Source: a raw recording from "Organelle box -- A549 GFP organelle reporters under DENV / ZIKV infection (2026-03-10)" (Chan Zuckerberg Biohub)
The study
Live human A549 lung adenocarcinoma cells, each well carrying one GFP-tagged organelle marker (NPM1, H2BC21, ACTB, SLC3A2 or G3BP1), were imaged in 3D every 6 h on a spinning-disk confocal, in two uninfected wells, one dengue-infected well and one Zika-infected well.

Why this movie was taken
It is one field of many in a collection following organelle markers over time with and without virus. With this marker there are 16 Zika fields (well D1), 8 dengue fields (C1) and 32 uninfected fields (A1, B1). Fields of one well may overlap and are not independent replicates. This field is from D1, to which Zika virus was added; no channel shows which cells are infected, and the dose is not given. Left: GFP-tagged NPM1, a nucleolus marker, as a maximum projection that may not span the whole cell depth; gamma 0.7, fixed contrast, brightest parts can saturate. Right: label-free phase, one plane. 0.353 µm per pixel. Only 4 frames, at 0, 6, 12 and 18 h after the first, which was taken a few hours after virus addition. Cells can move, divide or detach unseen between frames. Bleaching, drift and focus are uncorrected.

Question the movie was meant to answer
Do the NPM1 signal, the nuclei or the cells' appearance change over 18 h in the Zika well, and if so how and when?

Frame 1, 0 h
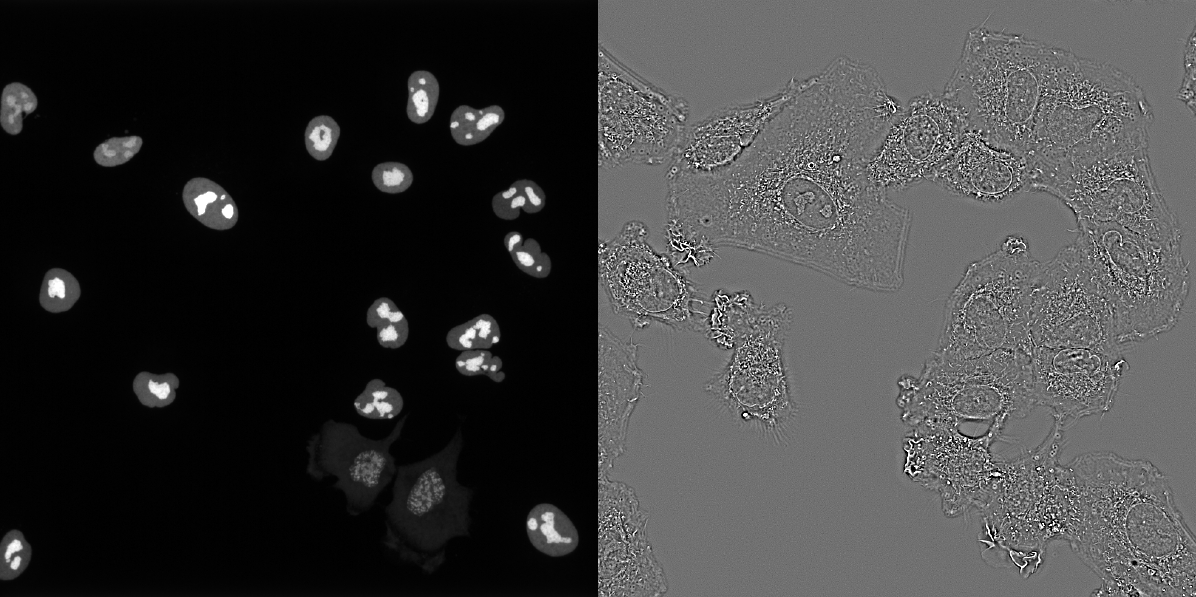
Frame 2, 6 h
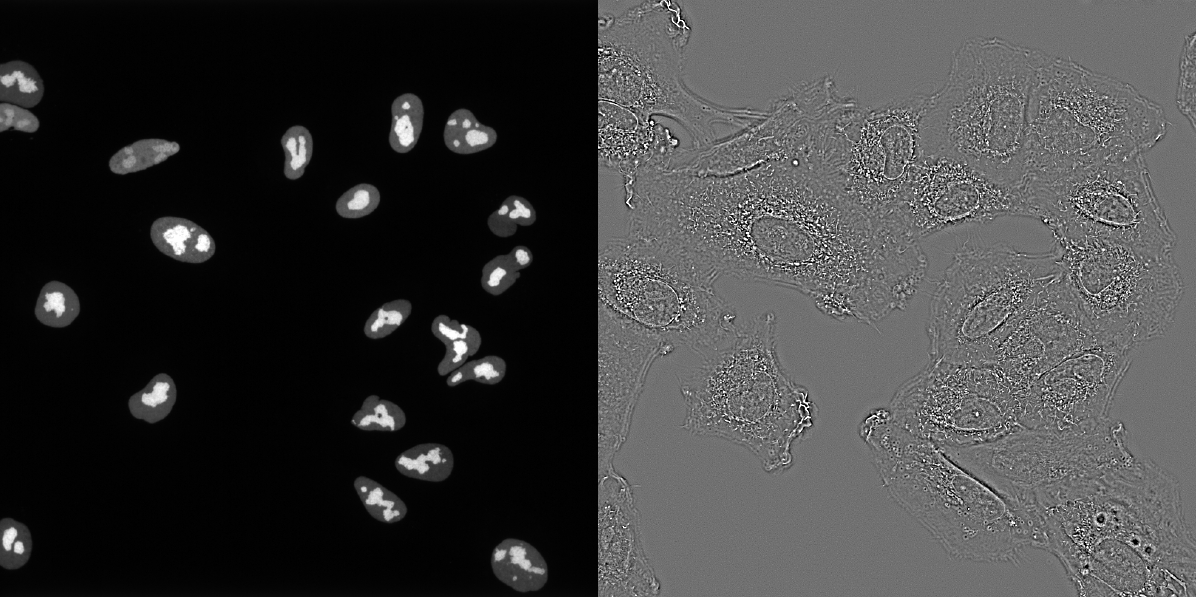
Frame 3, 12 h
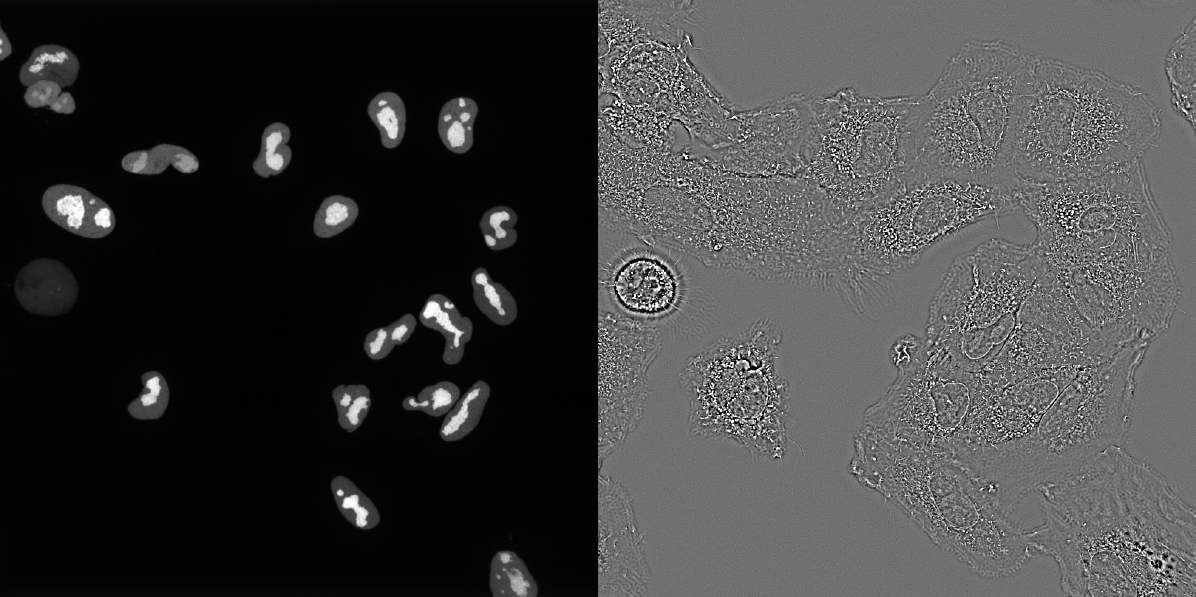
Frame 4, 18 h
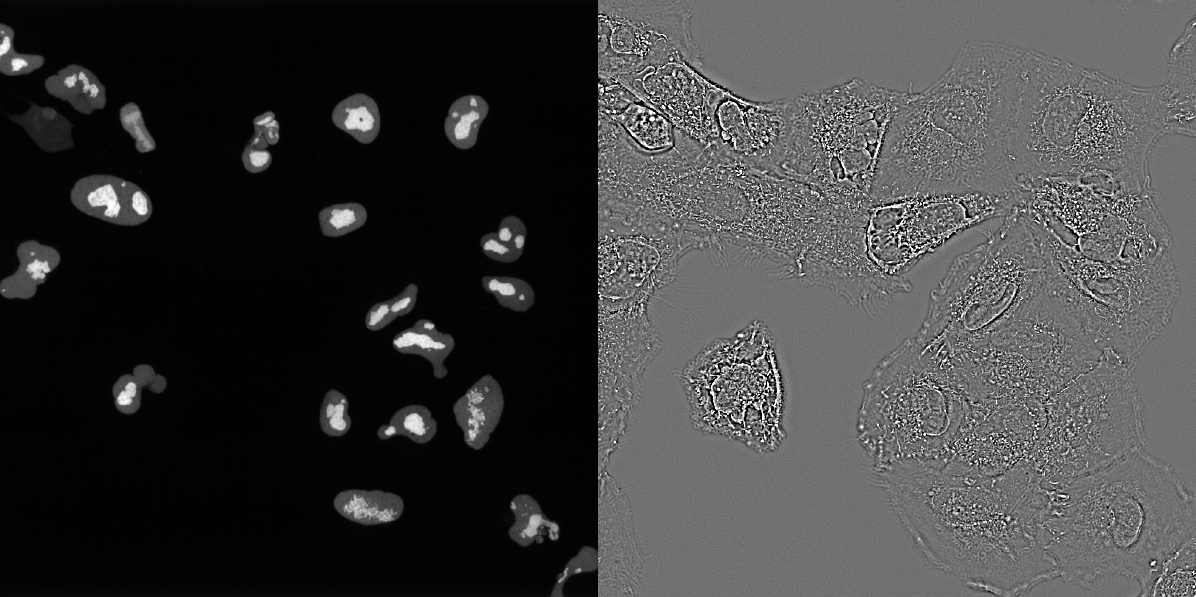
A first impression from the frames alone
Nucleus grows two rounded buds without nucleoli beside new compartments. Seen: the nucleus is compact at 0 and 6 h and bent at 12 h, when a sharp-edged bubble and a crescent without NPM1 touch one end. At 18 h it has a main lobe holding the nucleolus plus two rounded, fainter lobes without NPM1-rich bodies, and large compartments fill the cell. With no neighbours, crowding cannot explain the deformation. Inference: swollen ER or endosomal membrane may squeeze or weaken the envelope so that nucleoplasm, perhaps with chromatin lacking active rDNA, bulges out. Zika-associated ER vacuolation is known from other work, but infection is unmarked here, and stress or early death could look similar.

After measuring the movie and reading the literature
One nucleus grows two nucleolus-free buds
In one isolated lung cancer cell given Zika virus, the nucleus gained two round bulges without nucleoli while bubble-like compartments filled the cell, but similar bulges occur without virus (3 of 41 nuclei counted) and in a neighbour without such compartments, so no cause is shown.

The tests that would establish a cause could not be run: there is no infection marker, no DNA, lamin or ER label, no 3D stack, 6 h steps and no clearly isolated uninfected cell to compare. The tests that could be run gave no support for a link between buds and virus or compartments.

What is seen, in 1 cell: the nucleus goes from solidity 0.95 (0 and 6 h) to 0.90 (12 h) and 0.83 (18 h), when a main lobe of about 115 µm² keeps the nucleolus and two rounded lobes of about 44 and 29 µm² lack one, at 84% and 65% of its nucleoplasmic signal. Phase shows a bubble and crescent at the nuclear tip at 12 h and compartments through the cell at 18 h. The nucleus was already slightly concave and notched at 0 h, before visible compartments.

Could processing make it? The maximum projection can make overlapping pieces look joined and cannot separate a thinner bud from one with less protein. It cannot create the lobes, whose upper edges also appear in phase. Gamma was undone; the buds are unsaturated. Six-hour gaps hide the order of events.

Are the buds special? Shuffled scoring found nucleolus-free buds in 4/38 (0 h) and 5/41 (18 h) nuclei in three Zika fields, 2/16 and 1/25 in two uninfected fields, and 3/8 and 3/14 in one dengue field. They neither need virus nor clearly rise with it. In this field at 18 h, 1 of 6 conspicuously compartmented cells has such a bud, and 1 of the other 11; a compartmented neighbour has an oval nucleus.

What keeps a viral reading open is the wider class of deformed nuclei: bud or deep lobe 4/38 to 10/41 in Zika (p 0.14) against 3/16 to 3/25 uninfected, and low solidity 11/86 to 35/91 against 5/35 to 6/54. The second is inflated by touching and dead nuclei, and all Zika cells share one well. It would fit the published bean-shaped nucleus beside the Zika ER compartment (PMC8699624). Total nuclear signal fell 24% from 6 to 18 h, so damage is not excluded, though nucleoplasmic signal is kept.

Blebs in uninfected cells are well known (PMC11883270). What remains new is one coincidence of budding and vacuolation. I conclude: observation confirmed, cause unknown, ordinary blebbing most likely. Decisive: lamin, ER and DNA labels every 5-10 min with viral antigen afterwards, in isolated infected and uninfected cells.

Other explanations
1) Zika-remodelled ER bends the nucleus and buds follow, about 20%. For: published bean-shaped nuclei beside the Zika ER compartment; the rises in deformed shapes above. Against: no infection marker; the 0 h outline already concave; buds themselves not enriched. 2) Large compartments squeeze out the buds directly (first reader), about 8%. For: bubble and crescent touch the tip at 12 h. Against: of 6 cells with conspicuous compartments by my eye at 18 h, 1 has a nucleolus-free bud, against 1 of the other 11; the compartmented cell at (341,218) has an oval nucleus, solidity 0.97; texture against solidity rho -0.29, p 0.26, n 17. Too few to exclude it. 3) Early death/fragmentation, about 5%. For: falling total signal since 6 h and heavy vacuolation. Against: nucleolus intact, nucleoplasmic signal kept (167 to 165); no later frame. 4) Separate pieces or micronuclei overlapping in projection, about 2%: not testable here.

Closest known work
Nearest: PMC8699624 (opened by keyword): Zika in SNB19 cells gathers ER into a large compartment by 24 h and typically distorts the nucleus into a concave bean. Same: concave nucleus, similar hours. Differs: fixed and stained, infection known, other line; no rounded buds in the passages read. PMC11883270 (opened by keyword): nuclear blebs in uninfected MEF, HCT116 and other cells have about half the DNA density of the body. Same: dimmer attached protrusions. Differs: DNA/lamin, not NPM1, no virus. PMC10120019 (opened by keyword): lipid droplets indent hepatocyte nuclei. PMC9555206 (opened by keyword): Zika-induced vacuoles in neural progenitors; cites Monel 2017 (not opened) for ER vacuolization. PMC13761373 (abstract only): NLS-GFP time-lapse of blebs. Left as new: only the live coincidence of NPM1-poor buds and vacuolation in one cell.

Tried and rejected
Not runnable: frequency in isolated uninfected cells. I found no clearly isolated, whole uninfected cell with a measured nucleus in the two control movies, so the reader's decisive control is missing. Automatic bud detector: finds this cell but also mitotic, dying and touching nuclei, and missed visible uninfected buds; replaced by shuffled eye scoring, imperfectly blind because I had seen some nuclei, one scorer, 13 mitotic, dead or cluster crops excluded, and 0 h is already after virus addition. Phase texture is not specific to vacuoles: negative relation to solidity also in uninfected1_3 (rho -0.93 at 6 h, -0.62 at 12 h). Solidity p 0.0003 rejected: pools repeated cells and merges touching nuclei. My earlier statement that uninfected buds have no compartment nearby was too strong: at 6 h in uninfected1_3 a bubble-like outline lies near (330,230), close to lobed and budded nuclei; no cell there is filled with compartments. Uninfected bud/main ratios 0.29, 0.85, 0.58: the 0.29 has a main-lobe sample possibly brightened by the nucleolus. One misplaced bud coordinate in a check was remeasured in a check. My earlier 'no signal leakage' is withdrawn.

